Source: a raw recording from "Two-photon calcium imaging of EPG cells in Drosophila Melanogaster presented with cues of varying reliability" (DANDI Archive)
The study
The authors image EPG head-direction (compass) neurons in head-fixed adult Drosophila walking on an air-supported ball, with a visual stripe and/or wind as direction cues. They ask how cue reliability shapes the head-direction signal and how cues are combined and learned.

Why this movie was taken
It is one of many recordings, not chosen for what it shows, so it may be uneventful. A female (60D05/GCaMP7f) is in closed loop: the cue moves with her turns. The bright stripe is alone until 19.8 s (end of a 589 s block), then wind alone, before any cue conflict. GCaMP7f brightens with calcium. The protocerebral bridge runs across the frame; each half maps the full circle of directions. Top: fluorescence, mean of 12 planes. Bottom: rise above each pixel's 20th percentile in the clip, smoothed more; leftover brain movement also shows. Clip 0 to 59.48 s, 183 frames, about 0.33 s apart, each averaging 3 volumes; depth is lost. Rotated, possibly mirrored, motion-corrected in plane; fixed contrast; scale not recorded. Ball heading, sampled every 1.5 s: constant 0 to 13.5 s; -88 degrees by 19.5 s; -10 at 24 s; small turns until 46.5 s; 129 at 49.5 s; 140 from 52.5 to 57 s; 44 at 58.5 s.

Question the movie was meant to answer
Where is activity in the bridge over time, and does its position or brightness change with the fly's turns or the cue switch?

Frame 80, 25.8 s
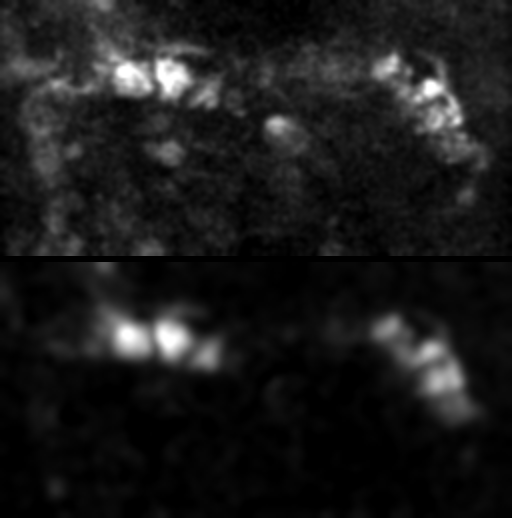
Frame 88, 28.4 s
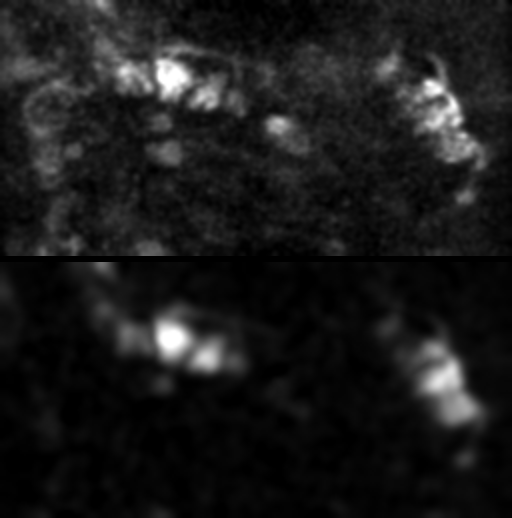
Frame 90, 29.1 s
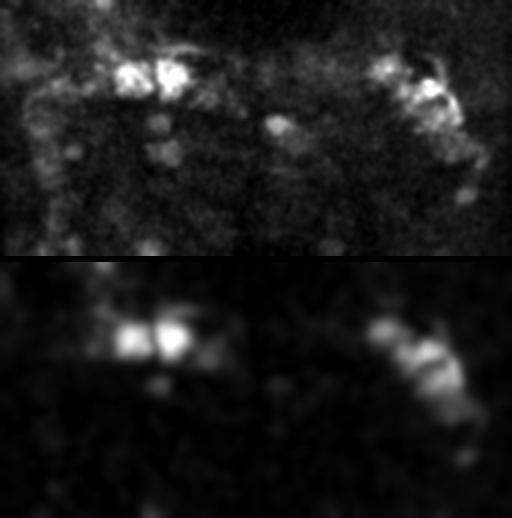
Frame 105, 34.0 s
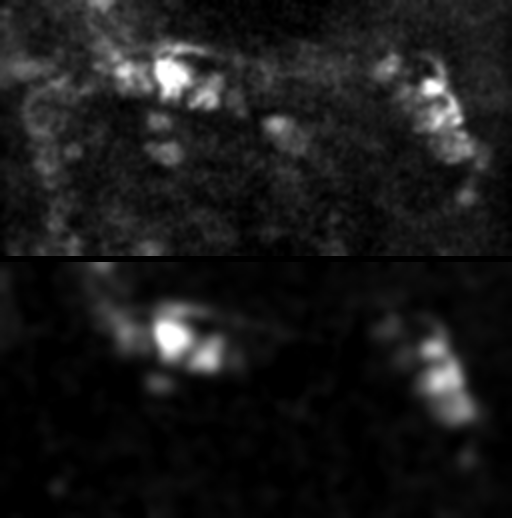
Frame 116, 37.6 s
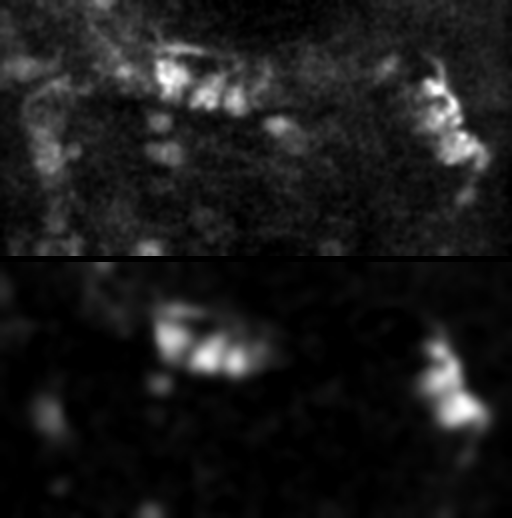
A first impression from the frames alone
Offset between bump and ball slips in one direction, like a ratchet. Seen: the bump ends progressively further medially in the first half and laterally in the second (25.8 to 28.4 s, 34 to 37.6 s). Negative ball turns at 33 to 34.5 and 36 to 37.5 s give lasting steps, whereas the positive turn at 34.5 to 36 s gives only a passing lean, and the positive turn near 24 s is followed and then largely undone. Inference: turn-driven updating may have unequal gain for the two directions, so ordinary left-right turning would accumulate as drift; alternatively the bump is being pulled to a wind-set offset. A directional bias predicts continued slip, re-anchoring predicts a stop. The 7.5 s hold after 37.6 s fits the latter but does not decide it. Against a simple ratchet, the small positive turn at 28.5 to 30 s moved the bump more than the ball.

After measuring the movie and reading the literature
Fly's compass loses step with its turns
In one fly walking in wind, the brain activity that marks heading shifted one way in steps while the ball heading ended almost where it had been, but three later large turns (two one way, one the other) barely moved it, so a left-right ratchet is not supported and loose tracking is the simpler, untested reading.

EPG neurons mark a fly's heading as a bump of activity repeated in both halves of the protocerebral bridge. If the compass tracks the ball, the angle between bump and ball heading stays fixed. The first reader saw this angle slip one way in wind and suggested unequal updating for the two turn directions.

What cannot be settled comes first. Full-rate yaw, the rest of the wind block and the position of the wind nozzle are not available. Only two large turns precede the cue switch, so this clip cannot show that the switch caused the slip.

The slip itself is seen. The halves move together (r = 0.97-0.98), six estimators agree up to 46.5 s and the separately processed bottom panel agrees. Between calm periods at 19.5-22.5 and 39-46.5 s the offset rose by about 152-176 degrees. The listed steps are there, with a true reversal at 28.5-30 s. Averaging planes and volumes cannot easily move the peak glomerulus in both halves, but choosing a 24 s stretch that slips can make wander look directed.

Inside 22.5-46.5 s the directions look unequal, 0.9 against 0.2, at zero lag. This shrinks at 0.33 s and vanishes at 0.66 s; equal gain plus drift then does as well (p = 0.57 at 0.33 s, 0.04 at zero lag). After the switch the bump followed 3 of 5 negative and 2 of 8 positive turns at zero lag, which leans the ratchet's way but is too few to test usefully.

Later turns count against it. Two large positive turn intervals at 46.5-49.5 s left the bump in place, which a ratchet allows. One large negative turn at 57-58.5 s should have advanced it by 96 degrees and did not. That is one event with a second of imaging after it. The same period breaks a lasting wind-set offset, since the earlier hold was tested by only two turns above 10 degrees.

Of five other flies, one shares the sign of the asymmetry, two show the opposite, one is mixed and one untestable. Two of five slipped more than 200 degrees, one of them under a stripe.

I infer that this fly's bump was loosely coupled to the ball; why is untested. Bump and ball correlate at 24-37.5 s (0.72) and not at 37.5-58.5 s (-0.30). Low accuracy in some flies is what the source paper reports (PMC12321575), and drift in darkness was known earlier. One-way bias has been modelled in mice after a rotating cue. What remains new is only the turn-by-turn account of this minute.

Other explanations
1) DIRECTIONAL RATCHET (unequal self-motion gain), about 10%. For: gains 0.9 vs 0.2 at lag 0 in 22.5-46.5 s, all jackknife differences positive; fly 57, also in wind, has 5 of 6 expected moves for one direction and 1 of 5 for the other. Against: asymmetry fades with lag; symmetric gain plus drift does as well at 0.33 s; true reversals at 28.5-30 s; 0 of 1 large negative turn after the window moved the bump. That is one event, with only about 1 s of imaging after it, in a bump near the end of the right half.
2) RE-ANCHORING TO A WIND-SET OFFSET, about 15%. For: steady offset at 39-46.5 s, roughly 20-25 s after the switch; the source found about 30 s is needed after a cue shift. Against: only two turns above 10 deg tested that hold; afterwards the offset moved about 140-197 deg more. Re-anchoring again later is not excluded.
3) BALL ROTATION WITHOUT A REAL TURN (slip, grooming, tracking error), about 8%. For: three big ball movements without bump movement, then total stillness. Against: covariation at 24-37.5 s. Untestable here.
4) IMAGING OR BASELINE ARTEFACT, about 3%. Averaging 12 planes and 3 volumes can blur the bump and hide fast swings, and a baseline taken from this clip can bias glomeruli lit for long. Against it making the slip: peak glomeruli change in both halves and the bottom panel agrees. Depth is lost, so a single-plane check is not possible.
5) SAMPLING AND EXCERPTING, about 4% as sole cause. 1.5-s headings hide turns (bump swings of about 70 deg fall between samples), so per-turn gains are weak. A 24 s window chosen because it slips one way could be part of an unbiased wander; this can create the 'ratchet' look but not the net slip between calm periods.

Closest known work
PMC12321575 (opened, passages): nearest. Same data set and same phenomenon as block-level low encoding accuracy. Left as new: only the turn-by-turn description of this minute.
PMC5440168 (opened, passages): Turner-Evans 2017, EPG bump tracks turns in darkness with drift and larger low-frequency shifts, which it credits also to Seelig and Jayaraman 2015; left and right P-EN velocity tuning largely overlaps. Differs: darkness, no wind.
PMC10060160 (opened, passages): Ajabi 2023, mouse head-direction network drifts without cues and keeps rotating one way after a rotating cue, modelled by asymmetric recalibration of vestibular input. Closest to the ratchet idea. Differs: mouse, needs a prior rotating cue.
PMC9286743, PMC11365315, PMC11065082 (abstracts in search only): models of path-integration learning, cue integration, gain recalibration.
PMC4704792 (tried, not in open collection).

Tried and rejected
Fly-general ratchet: sign differs between flies. Constant drift at all times: none while still at 0-13.5 s and little at 39-46.5 s. Claim that tracking worsened because of the switch: withdrawn, because only 2 large turns precede it. Claim specific to wind: withdrawn, since flies 52 and 59 have low strength under a stripe. Brain movement, splicing, saturation: not the cause. Wind re-anchoring as a lasting state: not supported after 46.5 s. Common slip direction after switches: positive in 5 of 6 flies, about p = 0.2 by sign test, orientation possibly mirrored, fly 50 cut at 40 s. A best-correlation lag was replaced by three fixed lags because the asymmetry depends on it. Circular-shift test of bump-ball correlation after the switch in fly 54 is not significant (p = 0.15, 0.08, 0.31 at the three lags) but reaches its floor of 0.04 in flies 57, 52, 59 and 48 at one lag or more. Several literature searches returned mostly unrelated work; absence there is weak evidence.

